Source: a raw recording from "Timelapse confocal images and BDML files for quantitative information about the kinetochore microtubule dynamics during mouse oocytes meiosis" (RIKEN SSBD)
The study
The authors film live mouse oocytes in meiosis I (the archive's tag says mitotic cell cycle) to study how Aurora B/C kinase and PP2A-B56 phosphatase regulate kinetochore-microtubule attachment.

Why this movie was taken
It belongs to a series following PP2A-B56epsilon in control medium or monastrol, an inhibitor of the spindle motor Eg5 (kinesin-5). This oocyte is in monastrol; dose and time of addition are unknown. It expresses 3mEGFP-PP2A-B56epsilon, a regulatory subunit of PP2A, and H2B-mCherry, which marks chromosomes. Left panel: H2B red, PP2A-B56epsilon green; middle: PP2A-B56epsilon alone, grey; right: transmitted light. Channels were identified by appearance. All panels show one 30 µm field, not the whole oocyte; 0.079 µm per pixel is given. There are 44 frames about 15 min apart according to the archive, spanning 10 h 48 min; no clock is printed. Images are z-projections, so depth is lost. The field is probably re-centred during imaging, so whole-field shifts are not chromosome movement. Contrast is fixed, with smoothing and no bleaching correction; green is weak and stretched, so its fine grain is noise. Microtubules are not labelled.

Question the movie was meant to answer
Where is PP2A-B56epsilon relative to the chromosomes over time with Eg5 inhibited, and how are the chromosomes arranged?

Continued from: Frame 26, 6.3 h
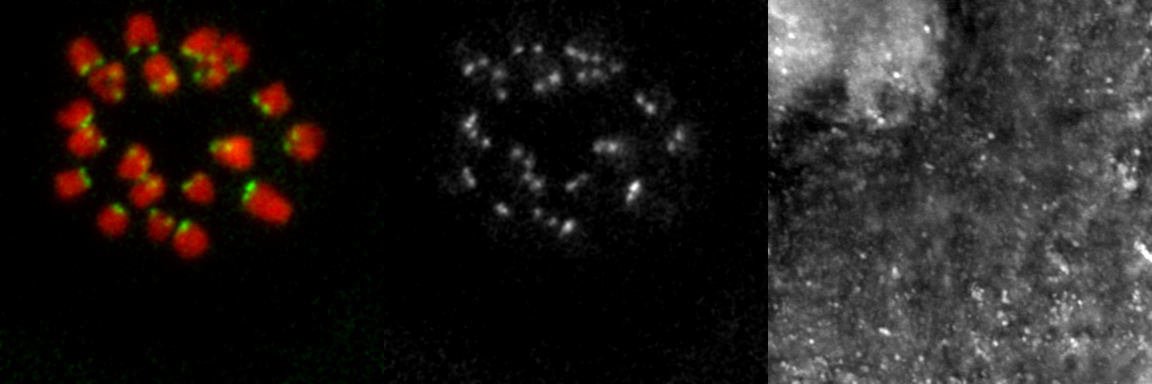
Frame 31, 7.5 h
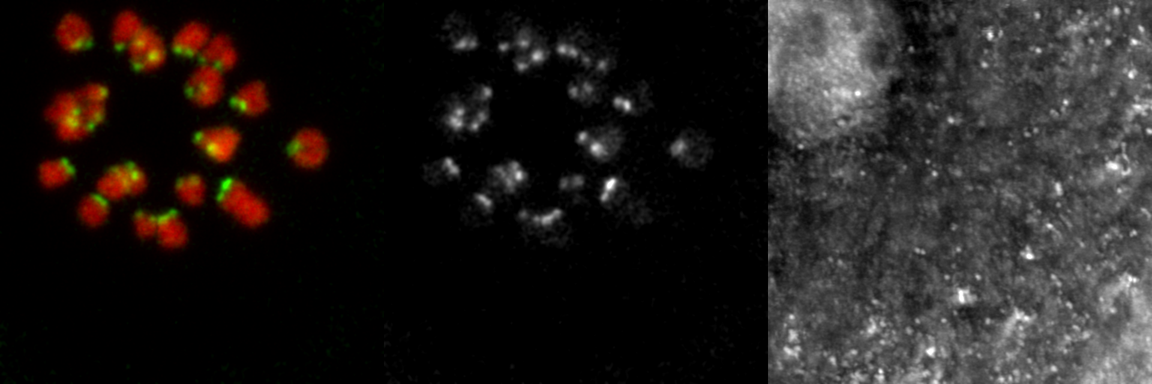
The bivalents hold their single-pole-like ring, with PP2A-B56epsilon still concentrated at inward-facing kinetochore ends, and neither a plate nor homologue separation appears. The large bivalent's bar persists, at times splitting into two foci across its inward end, and the wedge-shaped one keeps its tip inward. Such lasting orientation suggests stable attachments, probably syntelic.

One outer bivalent escapes further: its gap from the wedge-shaped one grows from about 5 to 7 µm, mostly between 6.5 and 7.0 h, then holds. Its focus still faces inward, so it probably stays attached to the pole by longer microtubules while polar ejection pushes its arms outward. Elsewhere, neighbours overlap or slide apart around a core that stays open, now about 7 µm across.

B56epsilon also faintly marks the chromosome bodies away from the foci. Leakage from H2B-mCherry is unlikely: around 1.5 h the H2B signal was brighter, yet the bodies showed no B56epsilon signal above their surroundings. A weaker pool therefore probably binds along the chromosomes, perhaps through shugoshin. The foci brighten only slightly, so loading near kinetochores is probably levelling off.

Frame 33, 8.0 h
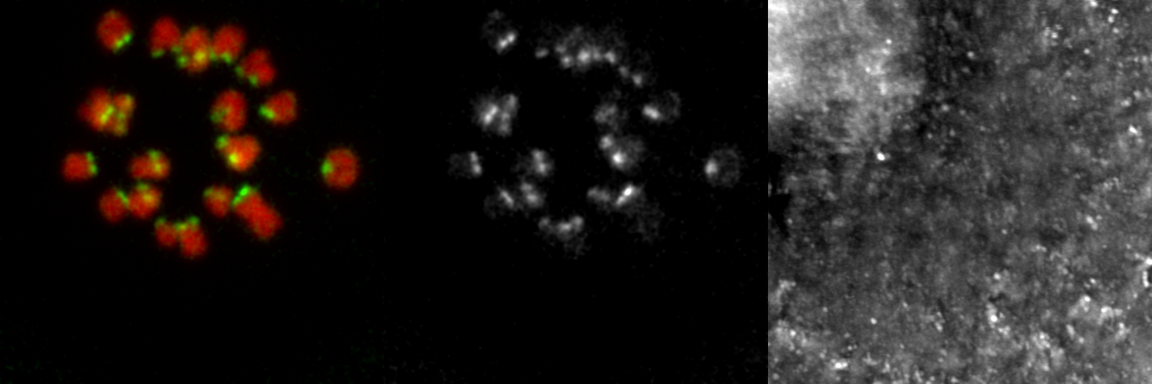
The bivalents keep their single-pole-like ring, about 23 by 19 µm including the outlier, and rearrange only locally. The overlapping mass just inside the ring resolves by 7.8 h into two bodies, which end about 2.3 µm apart; one slides against an outer neighbour while the other stays further inward. Each carries about two PP2A-B56epsilon foci, and roughly 19-20 bodies can be counted overall, so these are probably two bivalents unmasking rather than homologues separating.

Near the wedge-shaped bivalent, a neighbour leaves the chromosome above it and moves against the wedge. The wedge looks blunter, with two clear foci, perhaps both homologues' kinetochores as it rotates. The outlier moves further out, from about 7 to 8 µm from the wedge, with its focus still facing inward, so ejection still outweighs pulling without breaking its orientation.

Paired foci or short bars remain on the inward sides of most bivalents, strengthening the syntelic reading. Their brightness does not clearly rise, so B56epsilon loading still appears to be levelling off, with no sign of anaphase.

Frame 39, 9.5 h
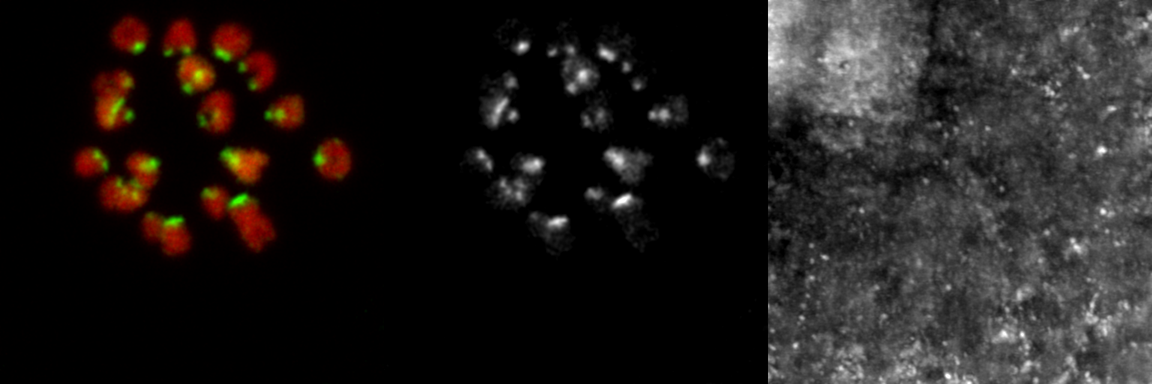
The bivalents remain in a single-pole-like ring, with no plate and no homologue separation about 9 h after envelope breakdown. The untreated oocyte of the same series was already separating its homologues about 7 h after its own breakdown, so this oocyte is late and may be held by the spindle checkpoint, although no checkpoint marker is shown.

The wedge-shaped bivalent regains its taper by about 9.0 h, with its foci inward again, so the blunter shape was probably a temporary rotation. Another bivalent moves about 2 µm inward out of its outer row, mostly by 9.0 h. Its foci overlie its body, which would fit a pole partly above or below it. One clustered mass stretches into two bodies, exposing a PP2A-B56epsilon bar about 2 µm long, while another pair merges, probably by overlap.

The large bivalent's bar stays inward. The outlier drifts back from about 8 to 6.3 µm from the wedge by 9.0 h, then out to 7 µm, its focus still facing the ring. B56epsilon loading changes little overall, so these probably syntelic attachments seem stable while bivalents still shift along the spindle.

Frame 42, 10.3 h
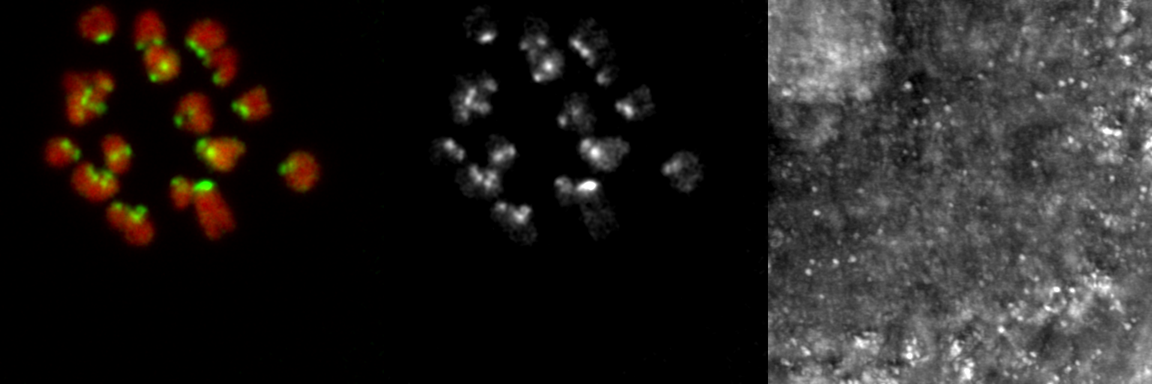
The bivalents stay locked in the single-pole-like ring, still without a plate or any homologue separation, so the oocyte remains in a prolonged prometaphase-like state. The main movement is in the outlier: between 9.8 and 10.0 h its distance from the wedge-shaped bivalent falls from about 7.4 to 5.8 µm, then partly recovers to 6.4 µm. Its PP2A-B56epsilon focus keeps facing the ring, which fits a chromosome still tethered to the pole and shifting as pole-directed pulling and outward ejection forces compete.

Elsewhere, a small bivalent detaches from the clump beside it by 10.3 h, and both keep B56epsilon foci. The long bar in the clustered mass breaks into several foci, probably as overlapping kinetochores rotate. The large bivalent's inward bar becomes thicker and brighter, perhaps from further loading or from its paired kinetochores overlapping more in projection. No general rise in foci follows, so B56epsilon recruitment still looks level, on attachments that are probably syntelic.

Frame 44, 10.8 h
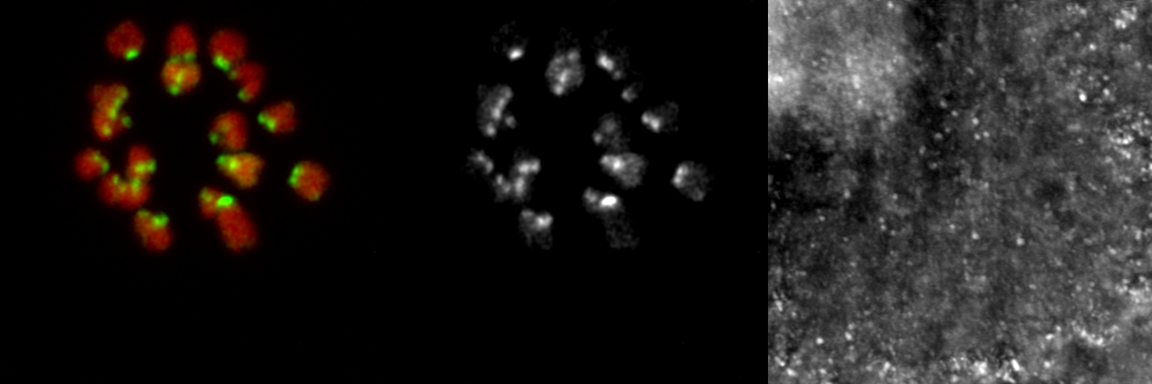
The bivalents end the movie still in a single-pole-like ring with no plate and no homologue separation, about 10.4 h after envelope breakdown. The set tightens modestly, from about 22 to 20 µm across its longest axis. The outlier contributes most: its distance from the wedge-shaped bivalent falls from 6.4 to 5.5 µm by 10.5 h, then holds. Its PP2A-B56epsilon broadens from a compact focus to an arc along the inward edge, perhaps both kinetochores turning into view. This return suggests pole-directed pulling has gained a little on ejection, with attachment maintained.

The wedge and the bivalent next to it draw together, and B56epsilon in the clustered mass realigns into a streak along its inward side. The large bivalent's inward bar persists. B56epsilon therefore stays concentrated at inward-facing kinetochores despite the apparent absence of bi-orientation. That fits stable syntelic attachment, though unlabelled microtubules leave this, and checkpoint arrest, as inferences.

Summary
Maturing mouse oocytes condense chromatin into 20 bivalents and use Eg5 to make a bipolar spindle. PP2A-B56 counters Aurora B/C at kinetochores and helps stabilize attachments. Here the nucleus excludes PP2A-B56epsilon until its envelope breaks down at 0.3-0.5 h. The nucleolus disperses by about 0.8 h and separate bivalents emerge from 1.0 h. They spread into a rounded set by 1.8 h and a hollow, ring-like one by 2.3-3.0 h, probably moved by microtubules and chromokinesins. B56epsilon gives hints of foci at 2.8-3.0 h and forms clear foci by 4.0 h. These strengthen quickly until about 7 h and only slightly afterwards, while the cytoplasmic signal falls. BubR1, Sgo2 or both could recruit it. From 4.3 h, many bivalents show paired foci or bars facing inward, which fits both homologues' kinetochores facing one pole. A core about 6 µm across is clear by 6.3 h. Bivalents then shift locally, and one outlier moves out and partly returns. At 10.8 h there is still no plate and no homologue separation, whereas the control oocyte was separating homologues by 7.5 h. This oocyte is therefore probably arrested or delayed in a prometaphase-like state.

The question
The movie answers the localization question clearly, and the arrangement question partly. PP2A-B56epsilon is outside the nucleus at 0.0 h, briefly enriched around the chromosomes at 0.5 h, and diffuse at 1.5 h. It is in discrete foci at bivalent edges by 4.0 h, and concentrated mainly on inward-facing sides at 7.5 and 10.8 h, with weaker signal over chromosome bodies. The bivalents form a ring-like set, never a plate. This fits a monopolar spindle with syntelic attachment, as monastrol gives a monoaster in other mouse oocytes [PMC4501430], but microtubules, poles and kinetochores are unlabelled and depth is lost. In the one control oocyte, foci appear at a similar time, about 3 h after envelope breakdown, but bivalents stretch and align, and B56epsilon nearly vanishes from them at anaphase I. Onset of loading therefore seems to need neither Eg5 nor bi-orientation. With one oocyte each and contrast set separately, monastrol's effect on B56epsilon level cannot be judged.

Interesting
1. Loading is late and gradual: foci become clear about 3.5 h after envelope breakdown and strengthen without a plate. This fits a proposed timer, in which rising Cdk1 and Plk1 activity recruits PP2A-B56 independently of tension [PMC7072534]. I am confident of the rise, because foci gain contrast over the haze, but only moderately of the cause. The epsilon isoform sits mainly at Sgo2-marked centromeres in human cells [PMC6398977], so the foci may not be a BubR1 pool. Test: measure foci against kinetochore and inner-centromere markers in control and monastrol oocytes, with BubR1 or Sgo2 binding removed.

2. B56epsilon also builds up over chromosome bodies from about 5 h. H2B-mCherry leakage is unlikely: the bodies show no such excess early, when H2B is brighter, and in the control the signal disappears at anaphase while H2B stays bright. This could be an arm pool bound through shugoshin, which might influence cohesin protection. Confidence is good that the signal is real, low for its binding partner. Test: deplete Sgo2 and stain endogenous B56epsilon.

3. The outlier moves to about 8 µm from its neighbour at 7.8-8.0 h, then returns unevenly to 5.4 µm, its focus still facing inward. Attachment may persist while ejection and pulling forces shift. Confidence is moderate for the movement, low for the cause. Test: image microtubules in 3D and inhibit the chromokinesin Kid.

